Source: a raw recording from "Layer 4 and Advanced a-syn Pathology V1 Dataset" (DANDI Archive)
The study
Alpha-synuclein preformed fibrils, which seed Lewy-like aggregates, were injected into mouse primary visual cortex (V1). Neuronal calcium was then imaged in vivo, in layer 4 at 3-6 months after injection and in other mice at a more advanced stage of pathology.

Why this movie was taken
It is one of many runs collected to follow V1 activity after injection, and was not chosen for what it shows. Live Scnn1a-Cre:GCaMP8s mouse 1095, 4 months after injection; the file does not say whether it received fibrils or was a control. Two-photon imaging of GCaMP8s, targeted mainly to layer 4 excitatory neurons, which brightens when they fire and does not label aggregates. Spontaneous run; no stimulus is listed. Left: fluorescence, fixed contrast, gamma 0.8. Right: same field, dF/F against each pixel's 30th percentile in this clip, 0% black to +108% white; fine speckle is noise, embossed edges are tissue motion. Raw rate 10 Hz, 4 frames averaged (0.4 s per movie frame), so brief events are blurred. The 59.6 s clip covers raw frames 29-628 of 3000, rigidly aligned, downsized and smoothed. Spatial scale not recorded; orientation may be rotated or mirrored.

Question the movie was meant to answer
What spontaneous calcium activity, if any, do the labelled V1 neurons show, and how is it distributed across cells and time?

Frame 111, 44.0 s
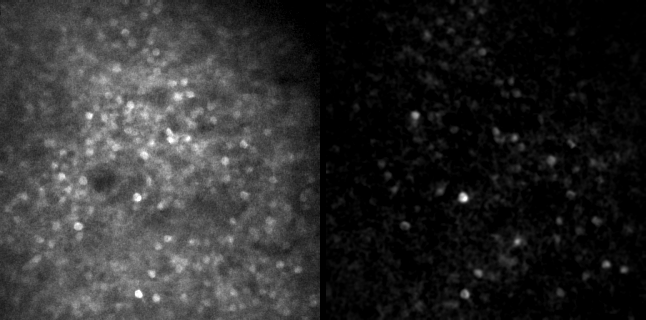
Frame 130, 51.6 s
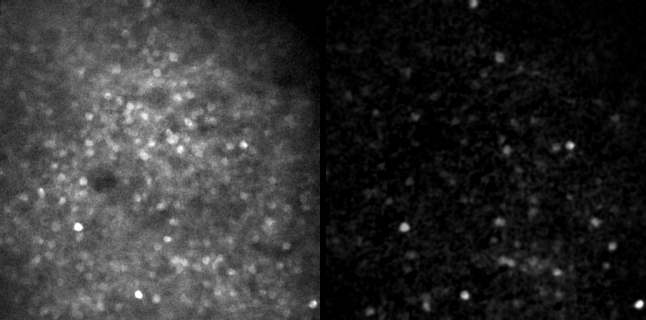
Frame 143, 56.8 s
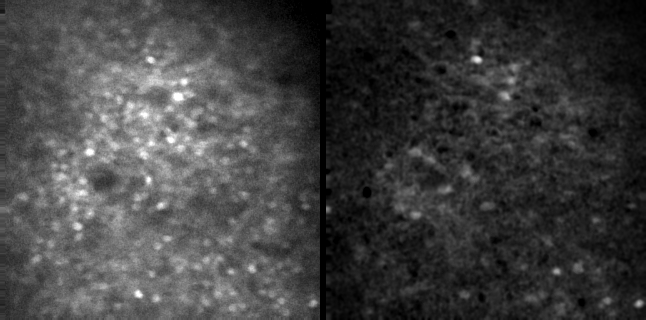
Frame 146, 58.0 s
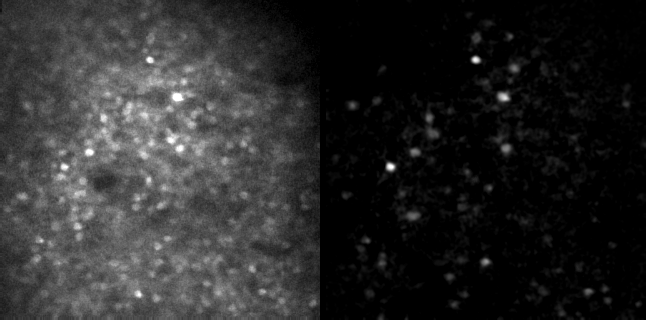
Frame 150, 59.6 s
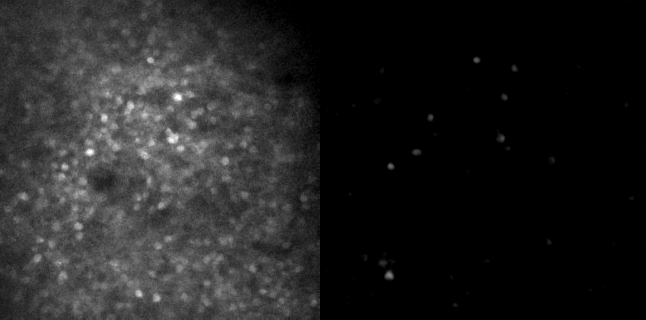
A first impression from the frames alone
The same small set of neurons brightens around both major tissue-motion episodes. Frames: at 38.8 s, during the sideways smear, two stacked upper somata and one right of the central cluster stand out. By 40.8 s the upper of the two is still raised, and a near-top soma and a central soma are bright. During and after the second motion episode (56.0-58.0 s), somata at matching positions are raised again: the same upper pair at 56.0 s, the central ones at 56.0 s, and the near-top one from 56.8 s. The upper member of the pair was also bright at 27.2 s, when streaks suggested movement. The notes treat these as separate sets. Inference: these cells may be driven by movement or arousal, or each movement may push the tissue to the same depth and expose the same cells. Against pure displacement, the near-top soma stays bright at 57.6-58.0 s after the haze clears, and the members peak at different times. The lower of the pair was also raised at 32-37 s without obvious smear, so it is not exclusive to motion.

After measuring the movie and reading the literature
Few neurons brighten near two tissue movements
In one minute of mouse visual cortex, four of five named neurons brightened near both big tissue movements, and in two of them this looks like real calcium signals, but most also brightened at other times and only one stood out when two smaller movements were included.

Do some layer 4 neurons in mouse visual cortex fire whenever the animal moves, or does moving tissue make them seem to? The tests that would settle it (behaviour records, an inert reference colour, all 3000 raw frames) cannot be run here, and those that could be run do not favour a movement-specific set.

Both movements are real: sharpness drops from about 0.009 to 0.0055 at 38.8-39.6 s and 0.0052 at 55.6 s. Four of five named somata brighten near both. Discrete onsets fall in both windows for only two of five, or one at a stricter threshold. The lower of the upper pair was already bright from 32 s. All five clip at white in some key frames, so peak sizes and peak times are uncertain.

For two somata the signal looks like calcium. The near-top cell lights up in place among nearly flat neighbours, then decays after the haze clears; the upper cell rises 0.8 s before visible blur. A small earlier movement is possible, since frame 96 is slightly soft. For the other three, a neighbour rose more in at least one episode, so isolation is not shown.

The cells are not tied to movement. The upper one also fires at 18.8, 22.0, 26.8 and 36.0 s. Averaged over all four motion onsets, only the near-top cell stands out (p=0.004, uncorrected among 238), and none responds at the fourth.

Across 238 ROIs the two episodes resemble each other (r=0.51; 95th percentile 0.30), but so does the texture between somata (0.47 against 0.12), and given that, the cellular similarity is unremarkable. Similar deformation would do this; shared neuropil calcium might too. Simulated smear also correlates with both responses across cells (0.31-0.52), although it would dim the named ones. Fifteen cells share onsets; depending on how rates are weighted, 9.4-12.4 are expected and p runs from 0.014 to 0.19. That is inconclusive. Elsewhere, two of seven episode pairs recur, in three testable movies, each with recurring texture.

I conclude that two neurons probably had genuine transients near both movements, and that a movement-driven set is neither shown nor excluded. Such drive would be known biology: most excitatory V1 cells correlate with running, stably per cell (PMC5289925); layer 4 was examined in PMC5030095, and axial motion confounds in PMC7318612. Nothing bears on fibrils, since injection status is unknown. Frame averaging and a one-minute excerpt limit timing and leave two main events; motion-triggered averaging of the full run with behaviour is the next step.

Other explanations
1. Movement or arousal drives a particular subset (about 0.25). For: r=0.51 between episodes; near-top cell p=0.004 over 4 onsets (5 of 238 cells reach p<0.01, about 2.4 expected; 19 reach p<0.05, about 12 expected); blur-kernel correlations 0.52 (near-top) and 0.49 (upper) with circular-shift p=0.02 and no shift as high, and 0.36 (lower), no shift as high. All p values are uncorrected, and these cells were chosen for brightening at the episodes. Against: the other four have p=0.07-0.43 over 4 onsets; the two central cells p 0.09 and 0.14 by kernel; none responds at frame 126; 2 of 7 pairs recur elsewhere.

2. Axial displacement exposing the same cells (about 0.1 for the two isolated somata; open for the other three and the diffuse pattern). For: texture recurs, and match to the median image stays lower for some 10 s after 38.8 s. Against: flat neighbours, decay in place, staggered onsets.

3. Lateral smear. Predicts falls of 7-16% in the named somata, not rises. But across all cells its prediction correlates positively with both responses (0.31-0.52), so smear does contribute to the population pattern. Removing it leaves r=0.61 in blurred and 0.41 in post-blur windows.

4. Common population fluctuation. (97,177) and (81,184) follow field brightness outside motion (0.49, 0.41; ranks 16 and 50 of 238); near-top does not (0.00). Partial explanation for the pair.

5. Fibril pathology: untestable; injection status unknown.

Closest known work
Nearest: PMC5289925 (passages opened). Most putative excitatory V1 neurons correlate with locomotion, and each cell's degree of correlation is stable over 14 days. Same: the same cells recur with movement. Differs: measured running over two sessions, not two blur episodes.

PMC5030095 (passages opened): two-photon imaging of mouse V1 layers 2/3 and 4, including 331 layer 4 excitatory cells, against running; locomotion effects vary among cells. Differs: GCaMP6f, measured running, no fibrils in the passages read; excitatory cells largely non-responsive in darkness on average.

PMC7318612 (passages opened): locomotion commonly moves mouse V1 axially by up to 5 µm, altering apparent signals. Covers the displacement rival, but at boutons.

PMC8643497 (passages opened): striatal fibrils, layer 2/3 of somatosensory cortex at 9 months; raised spontaneous activity, whisking response and synchrony, with a red reference (mRuby2). Different area, layer and injection site.

PMC9518861 (abstract only): two-channel correction of motion artefacts.

Left as new: nothing established; at most an example in GCaMP8s layer 4 of a fibril-study mouse of unknown injection.

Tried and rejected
Tile registration barely changed image match, so the remaining change is not simple lateral shift. Cell recurrence first looked strong (r=0.51, no lag-matched pair higher); it depends on the window: pre-blur with post-blur gives -0.05, pre-blur with blur 0.28, blur with blur 0.51, post with post 0.36. Without the six hand-placed ROIs, blur-blur is 0.44 and post-post 0.33. Onset overlap against all window pairs: 0.95% (strict threshold 3.3%) have as many shared cells, but other pairs reached up to 20 (strict 7).

My first version called the rate-weighted null decisive and named only one clipped cell. A check shows that the null is sensitive to its smoothing, and that all five named cells clip.

Display and excerpting: 4-frame averaging blurs timing to 0.4 s and can smear a movement within a frame; the right panel's 30th-percentile baseline can lift slow trends; clipping flattens peaks; 600 of 3000 raw frames give only two main episodes. Averaging or scaling cannot by itself brighten one soma among flat neighbours, but I cannot test the raw frames. Cross-session matching failed.

